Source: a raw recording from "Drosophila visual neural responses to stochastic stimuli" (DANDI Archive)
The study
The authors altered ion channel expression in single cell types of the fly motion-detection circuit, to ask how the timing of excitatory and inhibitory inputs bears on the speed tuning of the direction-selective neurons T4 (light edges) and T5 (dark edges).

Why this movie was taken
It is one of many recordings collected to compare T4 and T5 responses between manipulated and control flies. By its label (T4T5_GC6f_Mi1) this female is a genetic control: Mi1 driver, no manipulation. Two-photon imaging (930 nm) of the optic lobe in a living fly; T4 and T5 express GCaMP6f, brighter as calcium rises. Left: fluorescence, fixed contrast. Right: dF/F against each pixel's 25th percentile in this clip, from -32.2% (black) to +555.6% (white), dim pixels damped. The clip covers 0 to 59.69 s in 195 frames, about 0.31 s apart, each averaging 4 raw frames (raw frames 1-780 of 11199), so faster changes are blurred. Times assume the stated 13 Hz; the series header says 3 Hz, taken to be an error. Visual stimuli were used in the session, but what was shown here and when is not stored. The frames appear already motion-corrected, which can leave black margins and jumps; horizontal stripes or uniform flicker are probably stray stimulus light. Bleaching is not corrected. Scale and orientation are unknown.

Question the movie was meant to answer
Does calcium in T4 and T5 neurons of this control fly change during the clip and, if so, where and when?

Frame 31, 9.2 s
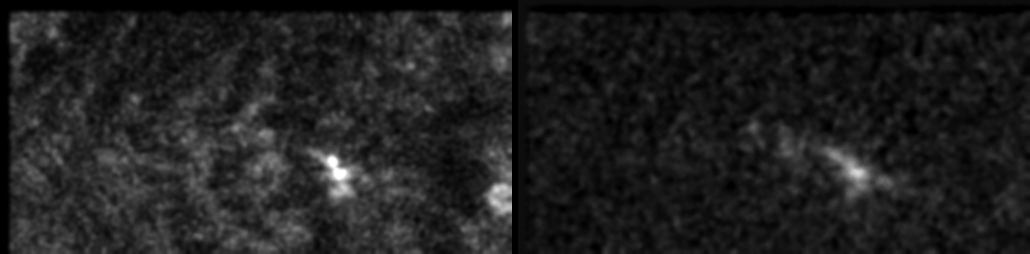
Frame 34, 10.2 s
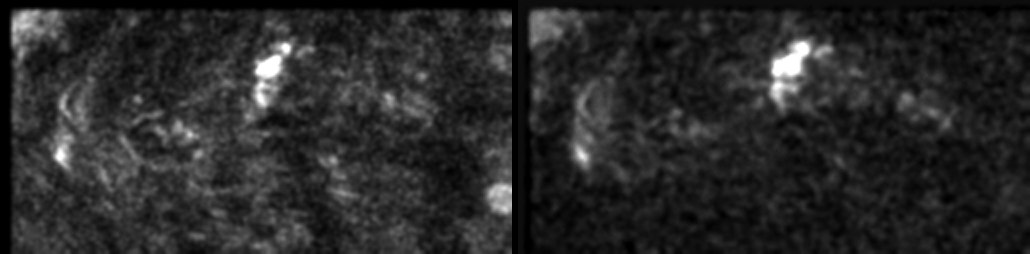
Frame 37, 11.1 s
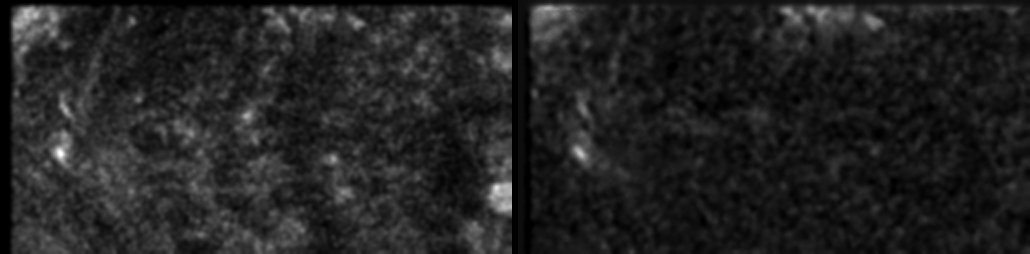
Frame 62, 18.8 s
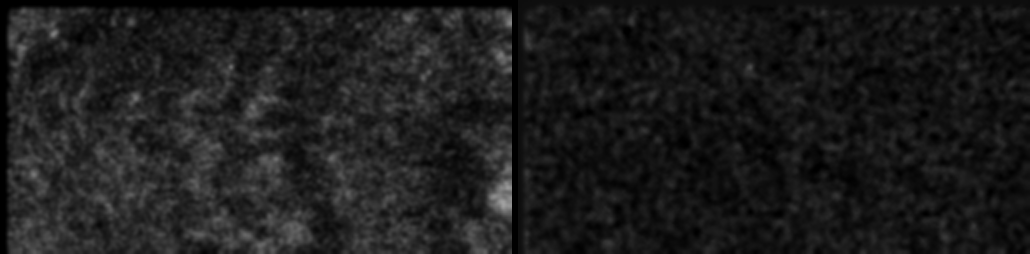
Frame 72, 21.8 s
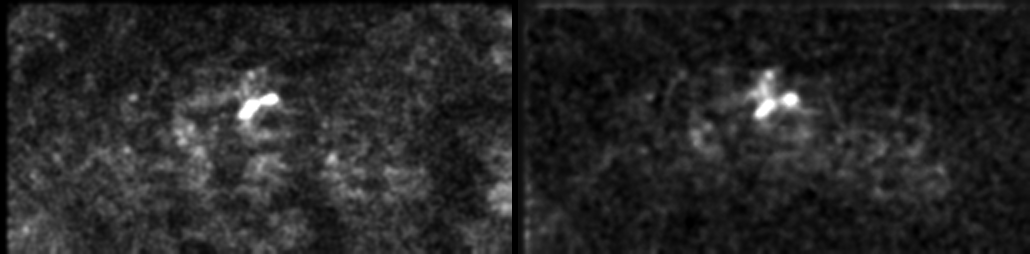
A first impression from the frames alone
Bursts alternate between two partner sets of processes, each seen in an outward and an inward version. Frames: the bursts near 9, 36 and 57 s also fill the corner patch and the steep, curved neurites near the side border. The bursts near 21 and 48 s leave those dark and instead fill a straight oblique process near the same corner. The 9, 21 and 57 s bursts run outward, while the 36 and 48 s bursts run inward. The order is therefore A outward, B outward, A inward, B inward, A outward. The notes report the direction reversal and the thin process but not this two-by-two pattern. Known: T4 and T5 prefer opposite contrast polarity, and terminals with different preferred directions sit in different layers. Inference: A and B could be T4 and T5 populations driven by alternating light and dark edges, or two sets of layers driven along different axes. With only five bursts, chance is not excluded.

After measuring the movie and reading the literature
Light and dark edges light different neurites
In this fly's visual system some nerve processes lit up in all three sweeps when the screen apparently brightened and another in both sweeps when it darkened, while activity ran first one way and then the other, as expected if light and dark edges crossed the screen in turn.

T4 and T5 neurons report the direction of moving light and dark edges respectively; each has four subtypes ending in four lobula plate layers (PMC5582866). The first reader saw two groups of processes alternate, each in an outward and an inward version.

What cannot be tested comes first: there is no stimulus record and no single-type driver, and only one full cycle plus one repeat is available.

The pattern is real in five of five bursts. The corner patch reaches 138-314% dF/F in the three A bursts and 8-25% in the two B bursts; the oblique process does the reverse (145% and 106% against 30-59%). Regions chosen from a single burst hold in the others, and most of the oblique process's A-rise is spill from neighbours. Activity runs outward in bursts one, two and five and inward in three and four, through different terminal columns. The grouping concerns neurites. Terminal maps sort as much by direction as by group, and the middle cluster fires in every burst. A burst at 0 s and a late response at 13-15 s lie outside the scheme.

The movie carries its own stimulus clock. Background steps up across A and down across B, by about 14 raw units. The step is the same in dim and bright tissue (14.3, 14.0, 13.7, 13.9 by baseline quartile), as added screen light would be. Signs match prediction in 21 of 24 transitions over six movies; the three failures are all in rec_15982536.

A border band chosen from the first brightening alone responded at the second (131-232%) and hardly at either darkening (9-42%) in five of five other flies, four with a verified clock. Light sweeps reversed order in four of five. The full two-by-two timing held in three, two of them with a verified clock; one fly showed no reversal and another almost no dark response.

The best explanation is light-edge T4 activity for A and dark-edge T5 activity for B, with opposite-direction layers for outward and inward. That A goes with brightening and B with darkening is measured here; cell type, dendrite or axon identity, and layer are inferred. Averaging four frames blurs timing but would not create the grouping; the 60 s excerpt could hide later exceptions.

None of this is new biology. Edges of both polarities in several directions are used to sort T4 and T5 terminals (PMC8769539), and PMC10522332 classifies regions by light versus dark edges. The source paper could not be read. What remains is practical: stray light can recover stimulus polarity where timing was not stored, in five of six movies here.

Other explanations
1. A and B are layers for different motion axes at one polarity. Against: neurites keep their group on reversal; brightness steps up for A and down for B; both sweeps share an axis. For: terminal maps group as much by direction as by polarity. About 4%.
2. Intrinsic waves or chance order. Against: similar cycle timing and a timing-locked band in 6 of 6 flies; r=0.90 repeat. For: only one full cycle here. Under 1%.
3. Stray light, motion, averaging or excerpting. Stray light is present, but about 14 raw units and uniform, whereas responses are local and 100-300%. Averaging four frames blurs timing and cannot invent the grouping. Excerpting could hide later exceptions. Blank frames occur only in rec_15983335. Under 1% as full cause.
4. Local ON/OFF luminance responses rather than motion. Against: the column recruited changes with direction, and order reverses. For: no stationary flash control; the border band itself was not shown to be direction-selective. About 5% for the terminals, untested for individual neurites.

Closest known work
Nearest: PMC8769539 (opened): T4/T5 terminals with GCaMP6f, full-contrast ON and OFF edges at 20 deg/s in four or eight directions; terminals sorted as T4 or T5 by contrast and direction selectivity. Same cells, indicator and logic; differs in imaging terminals and knowing the stimulus. Left as new: only this unlabelled raw sequence and the additive-light clock, a practical check and not biology.
PMC5582866 (opened): T4 ON, T5 OFF, four subtypes in four lobula plate layers, citing Maisak et al. 2013 (not opened); local apparent motion.
PMC10522332 (opened): light/dark-edge classification of regions; different question.
PMC5047565 (opened): directions activate different lobula plate sublayers; gratings, no polarity split.
PMC8371135 (opened): ON/OFF selectivity as background.

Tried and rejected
Jitter: at most 2 px. A dF/F>0.5 overlap index was noise-dominated (about 14,000 pixels pass in quiet windows) and discarded. The 0 s burst as a previous B-in event: rejected (r=-0.03). Whole-map correlation as proof of two sets: came out against (above). Peak-time rank correlation for light reversal in main was weak (-0.21 over 2,615 pixels, in a window that includes the 13-15 s response), dark -0.63; the reversal claim there rests on centroids. Other flies, light: -0.89 (rec_15982536), -0.66 (rec_15983222), 0.04 (rec_15983189), -0.69 (rec_15983115), -0.55 (rec_15983335); dark: -0.37, untestable, 0.40, -0.51, -0.61. rec_15983222 had 43 dark against 6,984 light pixels. Pixels dark-only in both sweeps: main 213, others 58, 0, 448, 63, 280. The background clock fails in rec_15982536: steps -1.8, +6.4, -15.0, -1.3. Later raw frames 781-11199 are not available.

